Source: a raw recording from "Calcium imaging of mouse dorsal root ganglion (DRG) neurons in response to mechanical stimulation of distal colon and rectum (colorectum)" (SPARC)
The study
The authors keep ganglia connected to the colorectum ex vivo in warm Krebs solution and image whole ganglia while applying distension, mucosal shear and then chemicals, to characterise colorectal sensory neurons and map where they lie.

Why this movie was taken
It is one of many routine recordings, not chosen for its content. It shows the L6 DRG of a female mouse (18.2 weeks, saline group). The file name indicates mucosal shear (fluid flow along the lining; 20-30 ml/min in the study). VGLUT2 sensory neurons express GCaMP6f (brighter when calcium rises); widefield. Only a small share of the neurons serve the colon. Top: fluorescence as deposited, reduced in size. Bottom: same field, aligned, rise over baseline relative to surroundings (black none, white 4%), lightly smoothed in space and time; it hides field-wide changes, and movement, focus shifts or debris can light it up. Rings or crescents there during shifts are probably dust. 175 frames, 0 to about 35 s (timing inferred from this mouse's other recordings), one frame in 12 kept, so brief events can be missed. Stimulus onset and scale not recorded.

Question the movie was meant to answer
Do any neurons in this ganglion change calcium during the shear recording, and if so which, when and for how long?

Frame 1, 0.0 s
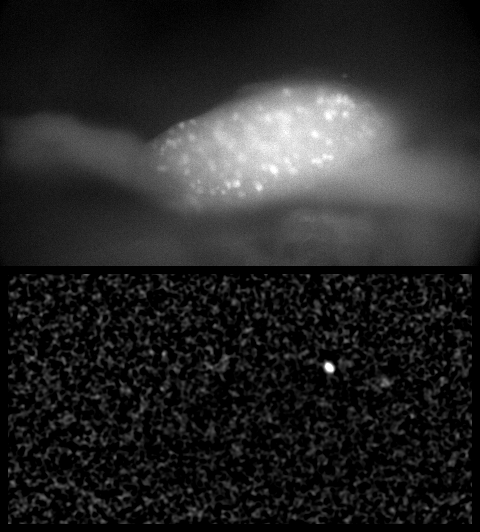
The L6 dorsal root ganglion is a capsule packed with sensory cell bodies, continuous at both ends with nerve or root. Each neuron is pseudounipolar: one branch of its axon runs to peripheral tissue, here the colorectum for only a few, and the other runs to the spinal cord. In colorectal afferents generally, flow over the lining can deform endings and open mechanosensitive channels. The resulting spikes can also enter the soma, where voltage-gated channels admit calcium and GCaMP6f brightens. The soma therefore reports firing that may have begun centimetres away, and the shear test asks which neurons are driven this way.

At this first moment nearly the whole ganglion is quiet, but one neuron already has raised calcium, standing out as a compact, soma-sized signal among the cluster of cells toward one end. Since stimulus onset is unknown, it may be responding to shear already under way or firing spontaneously; one frame cannot separate these. A fainter, diffuse patch nearer that end could be a deeper cell or slight movement. The many other bright somata show no local rise, so their brightness probably reflects GCaMP expression, resting calcium or depth rather than current firing.

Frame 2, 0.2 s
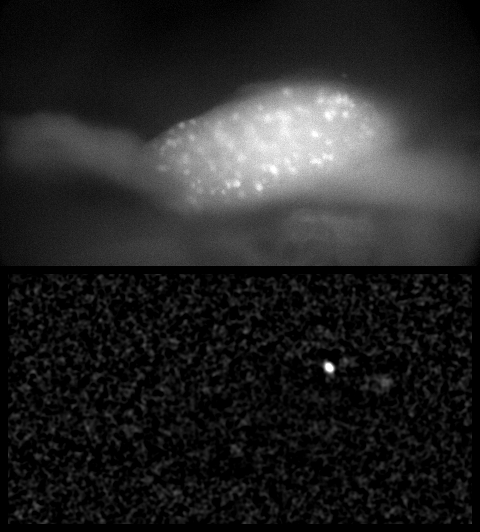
The same single neuron still holds raised calcium, and no other soma has clearly joined it. Its signal keeps its place and soma-like outline, which fits calcium within one cell better than passing debris. Persistence over 0.2 s says little about continued firing, though: GCaMP6f fluorescence typically takes some hundreds of milliseconds to fade after a burst, soma calcium can clear more slowly still, and the display is smoothed in time. The signal is also at the top of the display range, so a modest rise or fall within the cell would not show.

The diffuse patch nearer the ganglion's end remains faint and poorly bounded, so a deeper active neuron and slight movement at the tissue edge are both still possible. The rest of the ganglion shows only flicker. Whatever is driving the active cell, there is no sign so far of shared recruitment among its neighbours.

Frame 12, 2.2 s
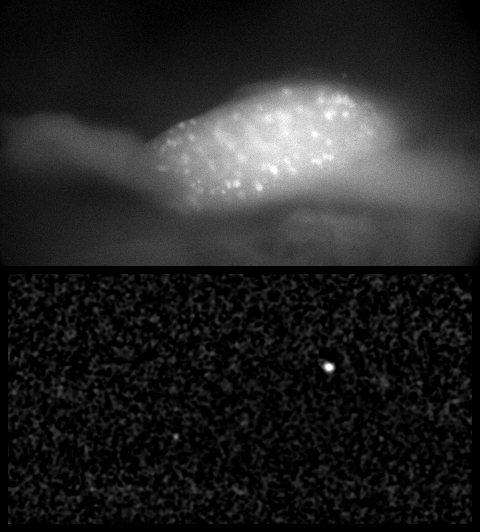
The active neuron has held its calcium up for the full two seconds. GCaMP6f's own fading after a short burst would struggle to explain that, so either the cell is still firing or its soma is clearing a large calcium load slowly. The saturated core dipped slightly near 1.2 s, recovered by 1.8 s and is now clearly smaller, which hints that calcium is starting to fall, though the clipped display hides the peak.

A second, much weaker signal has emerged toward the opposite end of the ganglion, faint at 1.6 s and clearer by 2.0 s. It is compact, but only about 60% as wide as the active soma and no resting cell body stands out at its place. A small rise in a small or partly buried neuron is possible; so is a speck of debris. If it is a neuron, its different timing and distance argue against spread between neighbours, and fit separate afferents firing independently or with different thresholds.

The diffuse patch has roughly halved since the start but is still there; a deep cell recovering and slight tissue movement both remain possible.

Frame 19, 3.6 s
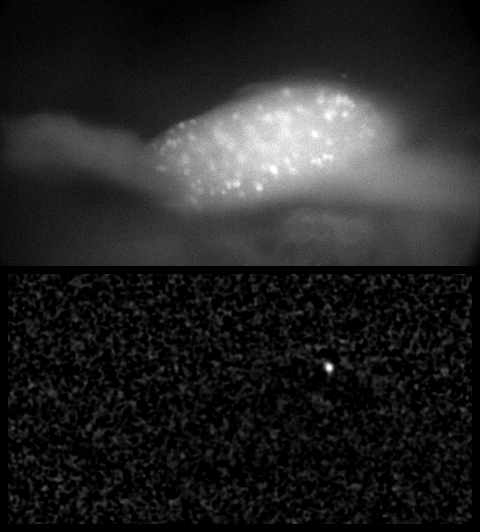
The active neuron is probably clearing its calcium, but unevenly. Its saturated core shrinks to 2.4 s, partly recovers near 2.8 s, then shrinks again by 3.4 to 3.6 s, while its position stays fixed. The fall is far slower than GCaMP6f alone would impose after one short burst. It probably reflects pumps and mitochondria gradually removing a large somatic load while irregular firing tops it up; the partial recovery favours some continued entry. If a stimulus is driving the cell, slowing would fit adaptation, but stimulus timing is not recorded.

The weak signal toward the opposite end fades by 2.6 s and is lost in the flicker by 2.8 s, so it fails the persistence test set earlier. Lasting about a second, it could be a few spikes in one afferent, but a small disturbance or drifting speck is equally plausible. No other neuron has clearly joined in.

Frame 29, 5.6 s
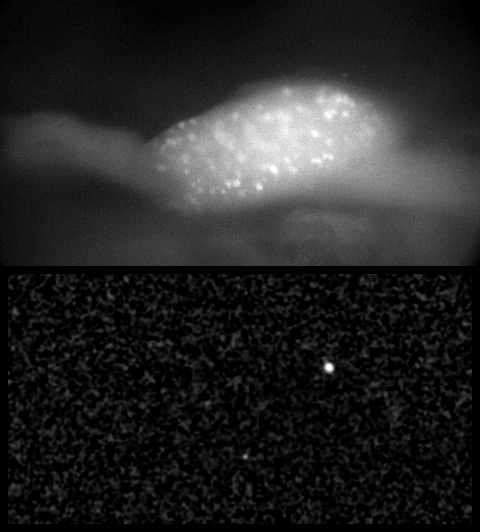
A second neuron now raises its calcium. It lies about two soma widths from the active cell, closer to the capsule, and brightens relative to its surroundings by about 4% by 5.0 s and 6% by 5.6 s, while other bright somata stay within about 1%. The difference display barely registers this, because it sets this cell's baseline too high. A third soma beside it may be rising by about 2%. The rise follows a slight shift of the whole ganglion at 4.4 to 4.8 s, less than a tenth of a soma. Other shear recordings in this dataset shift at the same moment, so flow probably begins here and these cells may be afferents it drives.

The original neuron takes up calcium again: its signal falls until about 4.4 s, then returns to the display ceiling by 4.8 s. Only fresh entry can explain a rise. Because its calcium was high before the shift, its firing did not begin with this presumed onset.

A compact point appears at 5.2 s along the ganglion's far edge, about a third of the ganglion's length from the one at 2.2 s. It is narrower than the active soma, so a small calcium rise and debris both fit.

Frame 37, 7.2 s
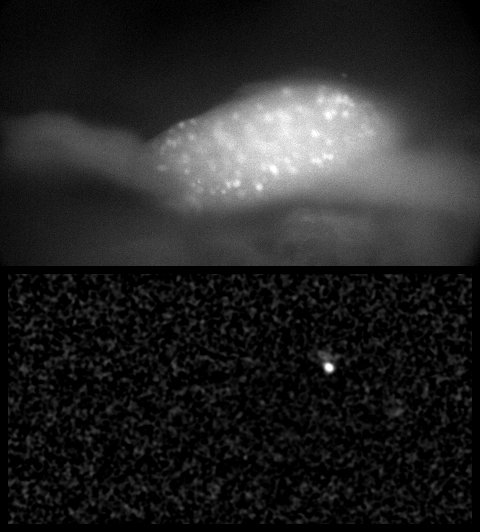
The neuron that began rising near 5 s now reaches a strong calcium level, about 8 to 10% above its start by 6.8 to 7.2 s, comparable with the original cell's own rise. It accounts for the dim one-sided patch that becomes visible beside the original neuron; the difference display understates it. It is compact and separately placed, so it is a neighbouring soma, not glow or an axon coil. Its climb takes about two seconds, longer than the ganglion's shift, which fits calcium building up during repeated spikes better than displacement. The third soma next to it holds a weaker rise of about 3%. Shared mechanical drive would explain neighbours rising together; coupling between somata is possible but not shown.

The original neuron sustains the calcium it regained, so entry is keeping pace with clearance, most simply through continued firing, although clipping hides changes at the peak.

The far-edge point strengthens to about 6.2 s and fades into the flicker after 7.2 s. About two seconds in one place could be a small calcium rise in one neuron, but its narrow size still allows debris.

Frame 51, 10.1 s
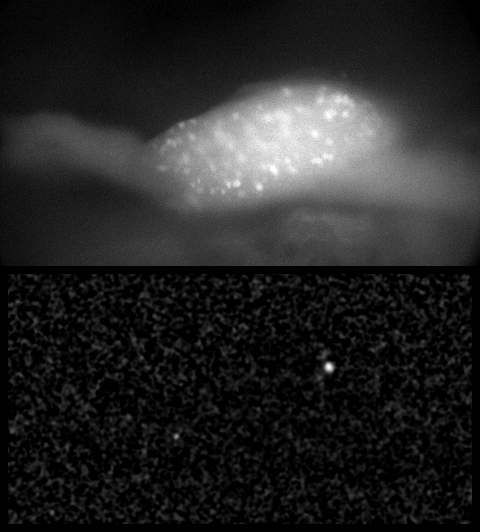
Two adjacent neurons now hold high calcium together. The neighbour that rose after 5 s stays on a plateau about 9% above its start from 7.2 to 10.1 s, so sustained firing is probably keeping entry level with clearance; its patch looks small and broken only because the difference display understates it. The third soma beside it keeps a weak rise of about 2%. The original neuron stays at the display ceiling to 9.9 s and then drops below it by 10.1 s, so in that cell clearance is outpacing entry, probably because firing has slowed. One soma falling while its neighbour holds steady points to separate inputs, and argues against movement of this cluster.

At the end of the ganglion away from these cells, a compact signal appears at 8.9 s, peaks near 9.7 s and is weaker at 10.1 s. It sits at the same place as the signal at 2.2 s, so one small source is recurring. A brief burst in one small or buried neuron would fit, but it is only about 60% as wide as the active somata, and debris is not excluded. A diffuse signal at the ganglion's nearby edge comes and goes, which favours movement there.

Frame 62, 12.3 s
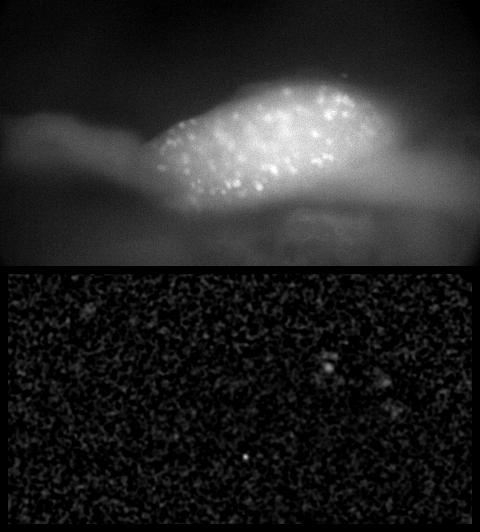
The original neuron is clearly losing calcium. Its soma falls from just below the display ceiling to about half the range by 12.1 s, so clearance is outpacing entry, most simply because firing has slowed or paused. The adjacent neuron holds its plateau, about 8% above its start, nearby bright somata change by no more than about 1%, and the ganglion does not step sideways. Movement therefore cannot account for the drop. The diffuse patches strengthening along the rim are a separate matter and may be slight displacement there.

The small source at the opposite end has not simply recovered from one burst, as I proposed at 10.1 s. It wavers, dimming around 11.3 s, strengthening by 11.9 s and falling to about half by 12.3 s. Sparse, repeated spikes would fit, though so narrow a source could be debris.

The far-edge point first seen at 5.2 s returns at the same place, faint from 11.3 s and sharp by 12.1 to 12.3 s. Recurrence at a fixed spot makes random flicker unlikely. Repeated small bursts in one neuron and an intermittently focused speck both remain possible.

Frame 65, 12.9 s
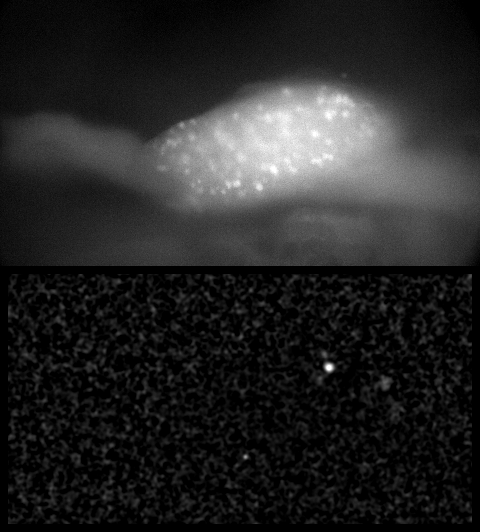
The original neuron is taking up calcium again: its signal strengthens by 12.5 s, more clearly by 12.7 s, and is back at the display ceiling by 12.9 s. Clearance cannot produce a rise, so a new burst of spikes admitting calcium would fit, continuing the waxing and waning first seen at 5.6 s. The adjacent neuron stays on its plateau, about 9% above its start, other bright somata are unchanged and the ganglion does not step, so a return of tissue position or focus is an unlikely cause. Calcium recovers within about 0.6 s in one soma while its neighbour holds level, which again points to separate drive.

The far-edge point stays in place and is still clear at 12.9 s, only slightly weaker than at its 12.3 to 12.5 s peak. Slow fading of a small calcium load in one neuron would fit, though its narrow size still allows debris. The small source at the opposite end sinks into the flicker, with no sign of renewed firing.

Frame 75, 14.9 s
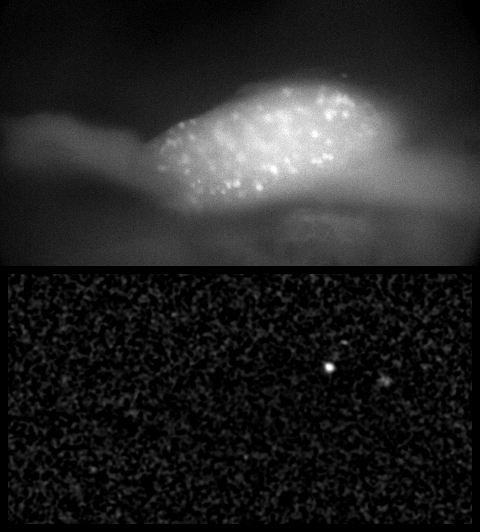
The original neuron is holding its calcium high, so the recovery at 12.9 s was not a momentary flicker. Its soma stays at the display ceiling, with a slight easing from about 13.5 to 14.5 s, and continued or repeated spiking probably keeps entry close to clearance. The adjacent neuron also remains raised, by about 8% over its start, and the third soma by about 3%, although their patches fade in the difference display. At least two cells are therefore active side by side, each following its own course.

A small signal persists from about 13.3 s, but it is probably not a recruited neuron. It is flattened, and it coincides with a speck just outside the ganglion's outline, where no sensory somata are expected, so a shifting particle or the capsule is likelier; it lit briefly near 7.9 and 11.3 s too. The diffuse rim patch strengthens to about 14 s and persists, which fits slight displacement there or a deep, blurred cell.

The far-edge point weakens slowly in place but is still detectable at 14.9 s. Over two seconds of fading fits a soma clearing a small calcium load, with debris still possible.

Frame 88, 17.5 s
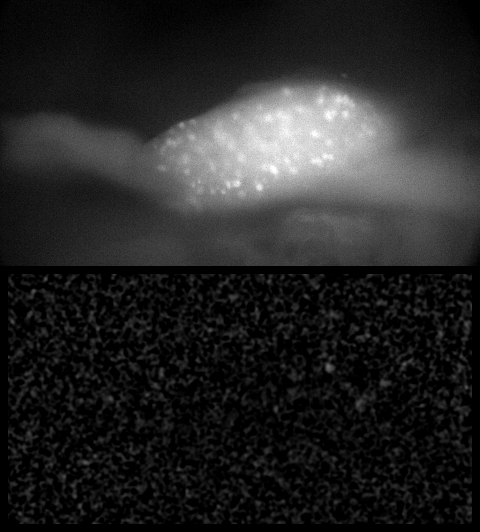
The original neuron is now losing most of its raised calcium. Its soma stays at the display ceiling to about 16.3 s, then dims steadily in place to a weak signal by 17.5 s. With entry no longer keeping pace, pumps and mitochondria are drawing calcium down, most simply because firing has slowed or paused. The ceiling hides when the fall began, so its true speed cannot be read.

The adjacent neuron keeps its calcium about 7% above its start, the third soma about 4%, and other bright somata do not change, so settling tissue is an unlikely cause. It also means that whatever sustains these neighbours has not stopped. If flow is driving them, the original neuron is falling silent while flow continues, which fits adaptation or a discharge unrelated to shear. This is the third decline in this cell, after irregular intervals, and supports waxing and waning discharge.

A faint patch appears at 17.1 s among somata between this neuron and the ganglion's far edge, and is still there at 17.5 s. It is too near the flicker to call another active neuron.

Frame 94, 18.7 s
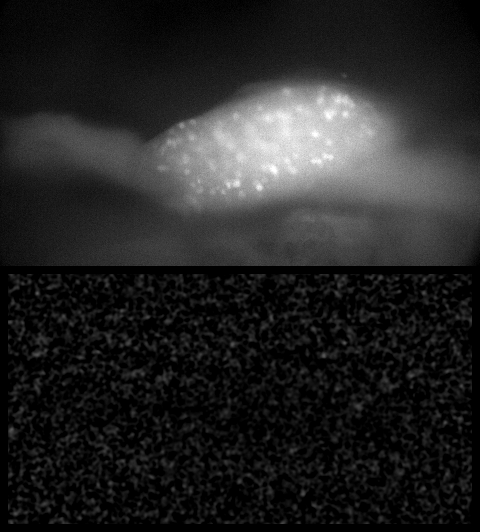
The original neuron has finished clearing its visible calcium load, but its two neighbours have not. Its weak signal lingers at 17.9 s and sinks to the flicker by about 18.5 s, without returning by 18.7 s. Calcium entry there has probably stopped or become very sparse, letting pumps and mitochondria bring the soma near baseline about two seconds after it left the display ceiling. A few isolated spikes could still go undetected at this noise level.

The adjacent neuron stays about 8% above its start and the third soma about 4%, so entry in both is probably still keeping pace with clearance. Their persistence makes a general end of stimulation an unlikely reason for the original neuron's silence; adaptation of its ending, or a pause in irregular discharge, fits better.

The faint patch toward the far edge weakens and becomes hard to tell from noise. The dim, slightly offset point near the original cell at 18.7 s lies at the adjacent neuron's position, and is that neuron's continuing signal, understated by the difference display, not renewed firing of the original cell.

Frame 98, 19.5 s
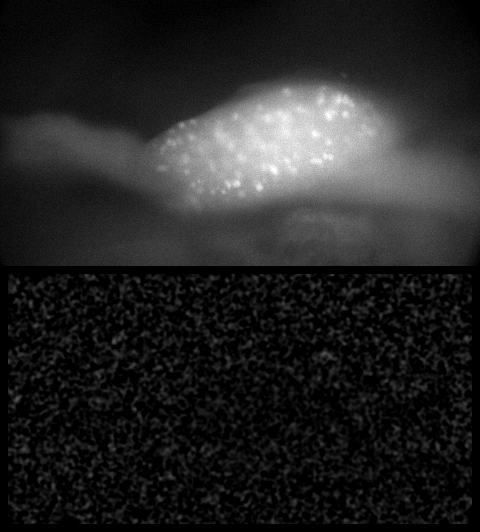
The original neuron stays quiet over this 0.8 s, with no convincing return of calcium, so entry there has probably remained absent or too sparse to outpace its pumps. Its two neighbours remain raised, by about 8% and 4% over their starting levels, and show no sign of falling. An adapted ending and a pause in irregular discharge both still fit the original neuron's silence; an end to a stimulus shared with its neighbours fits less well.

The faint, ragged patch that shows at 19.5 s among the clustered somata at that end lies over these two neighbours, not the original cell. It continues the offset point seen at 18.7 s. Its uneven outline is the blurred sum of two adjacent somata whose steady rise the difference display nearly cancels. It is therefore not the first trace of calcium re-entering the original neuron. No further soma joins in.

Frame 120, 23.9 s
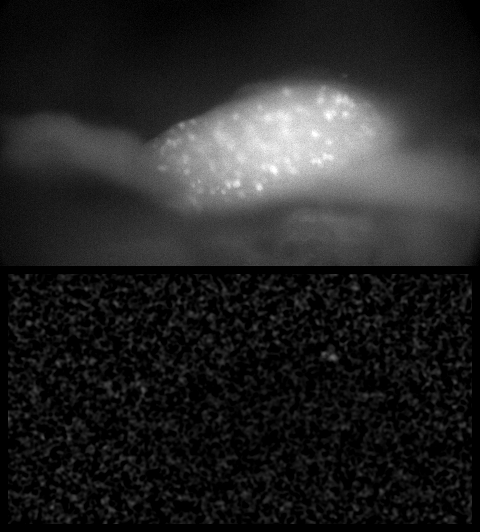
Two neurons beside the silent original cell keep their calcium raised throughout these 4.4 s. They stay about 9% and 4% above their starting levels from 19.5 to 23.9 s, so low or moderate firing probably keeps entry balanced against pumping. The two unequal lobes at 23.9 s are these two somata. They are one and a half to two soma widths from the original neuron, and both places brighten as separate round cells in a recording, probably of distension, from the same ganglion. One cell split by overlying tissue is therefore unlikely. The apparent waxing and waning of the ragged patch, strong at 20.9 s and weaker through 22.5 and 23.1 s, mostly reflects noise around a small displayed difference, so separate bouts of firing cannot be claimed.

A sustained plateau fits slowly adapting mechanosensitive endings under continuing flow, though the force at the endings is not recorded. The original neuron shows no return, and no other soma in the ganglion convincingly responds, so recruitment remains very sparse.

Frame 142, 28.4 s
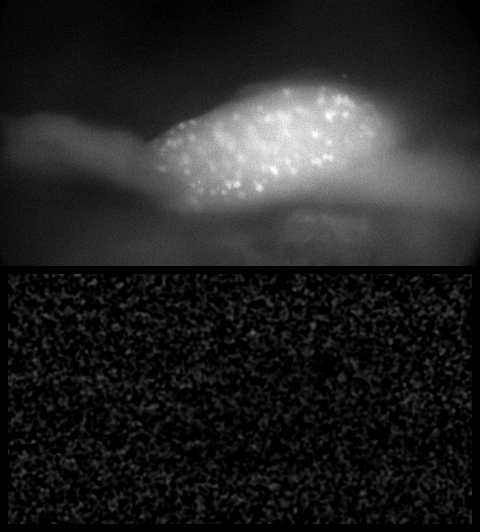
The two neighbouring neurons hold and slightly raise their calcium, then partly lose it together. They average about 9 to 10% and 5% above their starting levels from 23.9 s to about 27.0 s, then fall to about 6% and 3% by 27.6 to 28.4 s. Pumps and mitochondria overtaking a reduced entry would fit, as firing slows in both cells.

The fall follows a second small shift of the whole ganglion, between 26.4 and 27.2 s. Other shear recordings in this dataset shift at the same time, so flow probably stops here, roughly 22 s after the first shift. Loss of mechanical drive is then the simplest cause. Displacement alone is a weaker one, because just before this shift the ganglion lay where it had at the start, yet the first neighbour was about 10% brighter. The fall is incomplete: the difference display loses both cells, but the stronger one remains well above its starting level, so slow clearance or continued firing may persist in it.

The original neuron stays quiet, and no other soma convincingly joins in.

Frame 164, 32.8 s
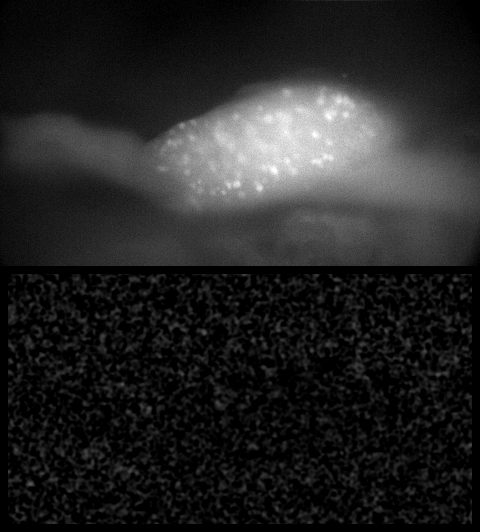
One neighbour of the original neuron still holds raised calcium over these 4.4 s. It stays steady at about 6 to 7% above its starting level, so clearance after the fall near 27 s is incomplete; continued firing, slow removal of a large load or a slightly changed focus could each keep it there. The difference display shows nothing because its baseline for this cell is close to that level. The second neighbour has sunk to about 2%, after a brief rise near 29.0 s that could be a few spikes.

The original neuron shows no calcium rise and has now been quiet for about 14 s, far longer than its earlier dips. That weakens the idea of an ordinary pause in irregular discharge, and makes a lasting change in its drive more likely. Its silence began well before the presumed end of flow, so adaptation or the end of a spontaneous bout fits better than loss of stimulus.

A faint diffuse patch comes and goes from about 29.4 s nearer the rim, several soma widths from all three cells. It has no somatic outline, so slight tissue movement is at least as likely as firing.

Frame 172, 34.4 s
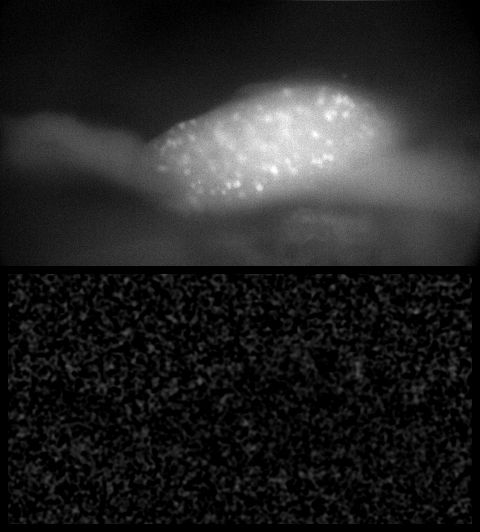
The ganglion shows no new convincing response. The neighbour that rose after 5 s keeps its calcium about 7% above its starting level and the weaker one about 2%, both without clear change, so entry and clearance in the stronger cell are close to balance or removal is very slow. The original neuron remains quiet.

A faint, narrow streak is present near the rim through 33.0 to 34.4 s. It lies more than three soma widths from the two neighbours and about four from the original neuron, so it is a separate source and not a return of the two-part signal. Its persistence at nearly one place makes random flicker less likely. A deep neuron firing sparsely, blurred by tissue above it, would fit, but the elongated, non-somatic outline fits a slight shift of the bright cells nearby at least as well. No other soma holds a rise.

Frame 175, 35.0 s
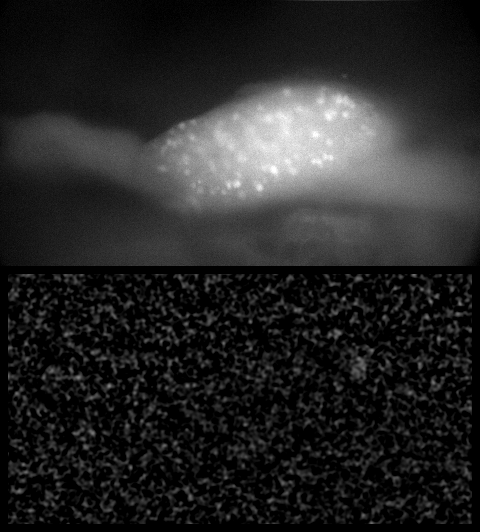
No neuron shows a convincing new calcium rise as the recording ends. The faint streak near the rim widens into a diffuse, mottled patch by 34.8 to 35.0 s, broader than the active somata and about four soma widths from the original neuron. A deep cell taking up a little calcium could look like this, but so could slight movement. Flicker rises across the whole field at 35.0 s, including outside the ganglion, probably because smoothing has fewer frames to average at the end, so the last step is not evidence of firing.

Overall, three neighbouring neurons changed calcium. The original one was high from the start, waxed and waned, and was quiet from about 18.5 s. A second rose from about 4.8 s, held a plateau to about 27 s, then fell only partly and is still raised now. A third followed it more weakly. The second and third start and fall with the ganglion's two small shifts, which probably mark flow starting and stopping, so shear is a reasonable but unproven cause for them. The original neuron was active before the first shift, so its firing did not begin with that flow.

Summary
L6 sensory neurons carry signals from peripheral endings to the spinal cord. Spikes that enter the soma admit calcium, which GCaMP6f reports, and pumps and mitochondria then remove it. In this ganglion three neighbouring neurons changed calcium. The first was already high at 0.0 s, dipped near 4.4 s, recovered by 5.6 s, dipped again from 10.1 to 12.3 s, was high from 12.9 to about 16.3 s, and reached baseline by about 18.5 s. A second, two soma widths away, rose from about 4.8 s to 8–10% by 7 s, held that plateau to about 27 s, then fell to 6–7% and stayed there. A third, beside it, followed more weakly, reaching about 5% near 26 s and falling to about 2%. The difference display understates the last two, because their long plateaus set its baseline.

The ganglion shifts slightly at about 4.4 and 26.6 s. Three other shear recordings, one from another mouse, shift at the same times, so flow probably ran between them.

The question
Yes: two neurons, in the cluster near one end, convincingly change calcium, and a third does so more weakly. The first is raised from the start to about 18 s, with dips (0.0, 5.6, 14.9 s). It was active before the presumed onset and fell silent before the presumed end, so its firing is unlikely to have been started by this flow. The second and third are raised from about 5 to 27 s (seen as two lobes at 23.9 s), and the second stays raised afterwards. Their timing fits flow, and at another focal plane the third rises again in a second shear recording, with a brief rise in the second. Shear is therefore their likely drive, though no flow or pressure trace proves it. All three also brighten in steps in a recording, probably of distension, at this focal plane, so they probably serve the colorectum. Two small recurring points, one at 2.2 and 9–12 s and one at 5.2–7 and 11.3–15 s, are narrower than somata and could be debris. The late patch near the rim is probably movement or a deep cell.

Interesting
1. The second and third neurons respond to shear and probably distension. In earlier work, afferents answering both were classed as muscular-mucosal, 18.4% of L6 colorectal afferents (PMC6513768). My confidence is moderate; repeated trials with recorded flow and pressure would test it.

2. The first neuron waxes and wanes while its neighbour holds steady, so movement does not explain it. It also brightens again at the end of the probable distension recording, after its neighbours recover. After-discharge or spontaneous firing could do this. I am fairly sure of the fluctuation but not of its cause; a long unstimulated recording would help.

3. The first neuron lies among the brightest somata but is not one of them at rest. Resting brightness may therefore poorly predict responsiveness, perhaps because it reflects expression or depth. My confidence is low to moderate, from one cell in a widefield image. Confocal imaging with retrograde colon tracing could test it.

